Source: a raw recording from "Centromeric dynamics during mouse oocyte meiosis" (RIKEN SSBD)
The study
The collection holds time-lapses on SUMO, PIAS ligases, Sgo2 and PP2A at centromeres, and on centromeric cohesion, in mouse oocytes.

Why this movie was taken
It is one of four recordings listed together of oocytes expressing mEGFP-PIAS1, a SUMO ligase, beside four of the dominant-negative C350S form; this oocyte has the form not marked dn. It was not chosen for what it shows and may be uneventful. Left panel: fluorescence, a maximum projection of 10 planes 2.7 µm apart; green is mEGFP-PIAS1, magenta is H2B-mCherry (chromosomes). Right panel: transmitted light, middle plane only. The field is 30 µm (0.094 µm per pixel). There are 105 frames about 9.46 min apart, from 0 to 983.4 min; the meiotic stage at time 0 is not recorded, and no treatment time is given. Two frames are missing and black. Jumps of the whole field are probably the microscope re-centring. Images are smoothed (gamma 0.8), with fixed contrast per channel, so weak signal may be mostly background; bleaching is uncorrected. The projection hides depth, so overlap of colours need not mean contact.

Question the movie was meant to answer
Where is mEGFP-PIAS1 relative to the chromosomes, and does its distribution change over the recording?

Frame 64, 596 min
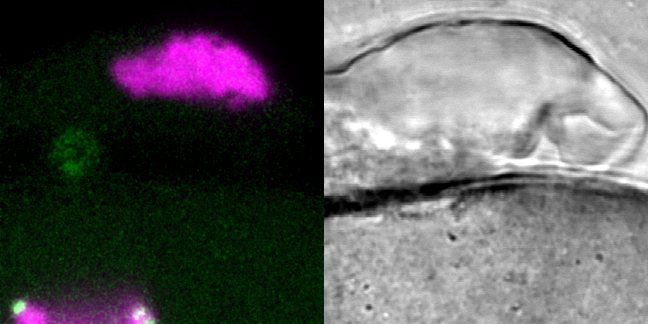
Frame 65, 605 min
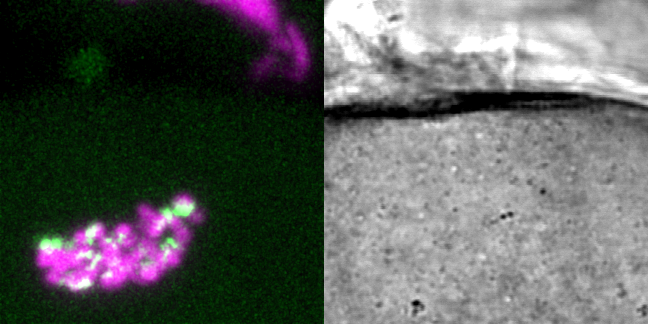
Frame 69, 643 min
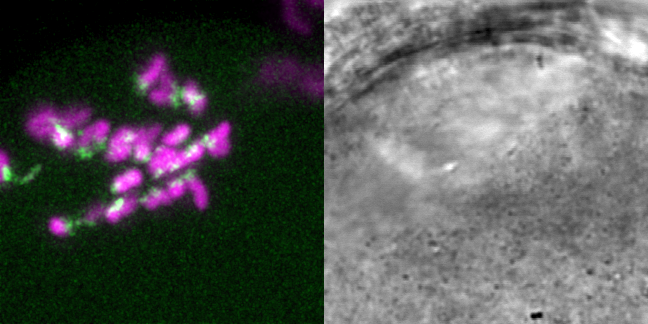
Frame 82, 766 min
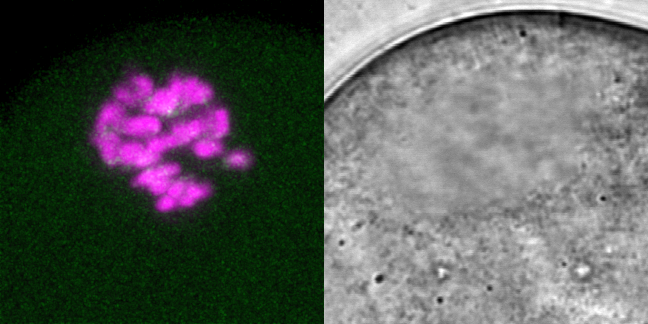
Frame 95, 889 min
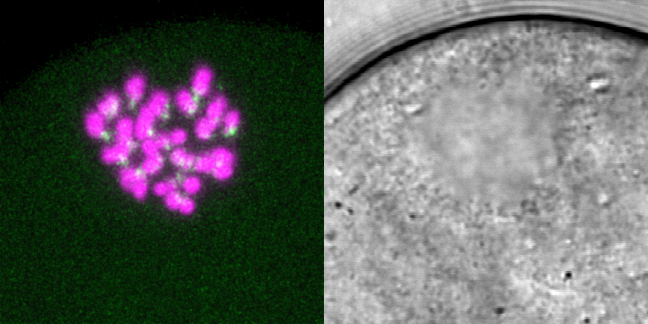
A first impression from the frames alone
PIAS1 foci dip while rods run parallel and recover when the dyads form a rosette, suggesting sensitivity to spindle tension or cell-cycle kinases. Seen: foci are intense at 605-615 min, weaker at 671-700 min, and mostly a diffuse coat with weak spots at 728-785 min, when rods lie parallel. They return from 813 min as chromosomes turn into a rosette with foci at inward ends. The notes found no matching change in H2B sharpness or in the haze, which argues against focus, bleaching or supply. Inference: strong foci coincide with dyads that are packed, scattered or radial, and weak foci with dyads sharing an axis. The well-aligned metaphase I plate likewise had only a coat. PIAS1 may therefore load on relaxed pericentromeres and leave stretched ones, as some centromere regulators do in other systems. A rise and adjustment of Cdk1 activity is an equal rival. Against a simple tension rule, foci persist at 955-983 min when the clear zone is oval again, although no plate has formed. The end-on view could also make the foci easier to see.

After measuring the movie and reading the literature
PIAS1 spots fade, then return, in meiosis II
In the two mouse eggs seen to reach the second meiotic division with this PIAS1 fusion, its bright spots fade as the new spindle forms and return hours later, but the return comes as the clear spindle area looks shorter in all four such eggs recorded together, and the movies do not show that tension drives it.

No drug, kinase or tension test exists in these movies, so the cause of what follows is untested.

PIAS1 helps keep sister chromatids together between the meiotic divisions, according to work cited in PMC12436617. The first reader saw its foci fade in early meiosis II and return, and proposed that tension drives it off.

The fade and return are seen in 2 of 2 oocytes that reach meiosis II. In the main oocyte, L2, focus brightness goes from 232 to 62-78, then to about 145; in L3 from 235 to 77, then about 174. Cytoplasmic signal is nearly flat, so bleaching and supply do not explain it. No foci appear in 0 of 2 dn movies, one uninformative late.

The projection does inflate the return. H2B edges sharpen, which the reader missed, and projected H2B total rises in 4 of 4 PIAS1 oocytes. Corrected by H2B, green rises 74% in L2 and 39% in L3, 11% in L14, and falls 27% in L1; H2B is partly saturated, so these are estimates. Blur-matching leaves L2 foci at 115-135 against 68. Isolated L3 chromosomes, which nothing overlaps, go from 62 (n=8) to 147 (n=5), but are 83 (n=4) at the end. The return is therefore real but smaller than it looks.

The return has company. The clear spindle zone looks shorter in all four PIAS1 oocytes, half-fall at 785-832 min, although L1 and L14 still carry bivalents. A shared culture or instrument event is my inference. It is measured in one plane, so tilt could produce it in three; in L3 the plate stays edge-on and shortening is well supported.

Evidence against simple tension sensing: L3 recovers with rods still parallel; its total starts up before its spindle shortens; stretched threads are bright in L1 and L3; and L1 correlates with spindle length in the opposite direction, +0.61. Evidence for it: inverse correlations in L2 and L3, -0.81 and -0.77, on autocorrelated series. Evidence against a pure division-cycle rule: L1 loads PIAS1 at about 473-549 min without visible separation.

I favour loading around the end of meiosis I, removal on meiosis II re-entry, and a late return linked to the common late change. The first is known in outline from Ding et al. 2018, not opened. What may be new is the loss and return in two oocytes. SGO2 redistribution by tension is a known relative by title only. Full-depth imaging with a centromere marker and nocodazole, with Cdk1 held, would decide.

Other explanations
(a) PIAS1 simply leaves stretched pericentromeres, about 0.12. For: foci inversely follow apparent spindle length in the 2 MII oocytes. Against: bright stretched poleward threads in L1 (frames 74-86) and L3 (66-70), 2 of 4 oocytes; L1 foci go 185 to 165 when the zone shortens; L3 total rises about 201k at 709 to 274k at 756 before its zone shortens, although H2B overlap could add to that rise. (b) Parallel rods versus rosette, about 0.05: L3 recovers with rods still parallel in a plate (frames 84-105). (c) Cdk1 alone, about 0.35 for the dip. For: low foci in M phase, high between divisions. Against: strong loading in L1 without seen anaphase, and return with no seen exit from MII; Cdk1 was not measured. (d) View, overlap, depth or focus as the whole recovery, about 0.15. For: H2B sharpness and projected H2B total both rise in 4 of 4. Against: G/H2B still rises in 2 of 2 MII oocytes, blur-matched foci stay near twofold in L2, and isolated L3 chromosomes rise 62 to 147. As a partial cause it is likely. (e) Bleaching or supply, below 0.05 for L2 and L3: background is nearly flat; for L14 expression accounts for much of the ramp.

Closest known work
Nearest opened paper: PMC12436617 (opened, passages), which reports Ding 2018 on SUMO/PIAS after anaphase I in mouse oocytes. Same pathway and stage; no PIAS1 imaging in the passages read. What is left as new is only the fall and late return of PIAS1 foci in MII, in two oocytes. PMC8013787 (opened, passages): kinetochore tension not required for cohesin deprotection at MII; a test of tension on a different process. It cites Gomez 2007 (PMC1796771, not obtainable), by title SGO2 redistributes with tension in meiosis II and mitosis: closest in form, other protein. PMC9194678 (opened, passages): SUMO and PML clients at peri-centromeric heterochromatin in mouse oocytes; no PIAS1 time course in the passages read. PMC5222697 and PMC4268692 (abstracts only): C. elegans PIAS and SUMO on chromosomes; SUMO conjugates rise in metaphase and fall in anaphase.

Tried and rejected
Rod-axis coherence by structure tensor showed no usable relation. Clear-zone length fails outside the field and around cytokinesis (L2 frames 58-76, L3 55-61), so correlations start at L2 frame 77 and L3 frame 69. L26 spindle timing was not testable because chromosomes lie at the edge. A first spot count was noise-dominated. My earlier statement that green total doubles independently of image quality was narrowed after the H2B overlap control. My earlier reading that all four spindles truly shorten was narrowed because tilt is not excluded in three. Searches on PIAS tension or Cdk1 control and on late spindle shortening found no direct precedent.

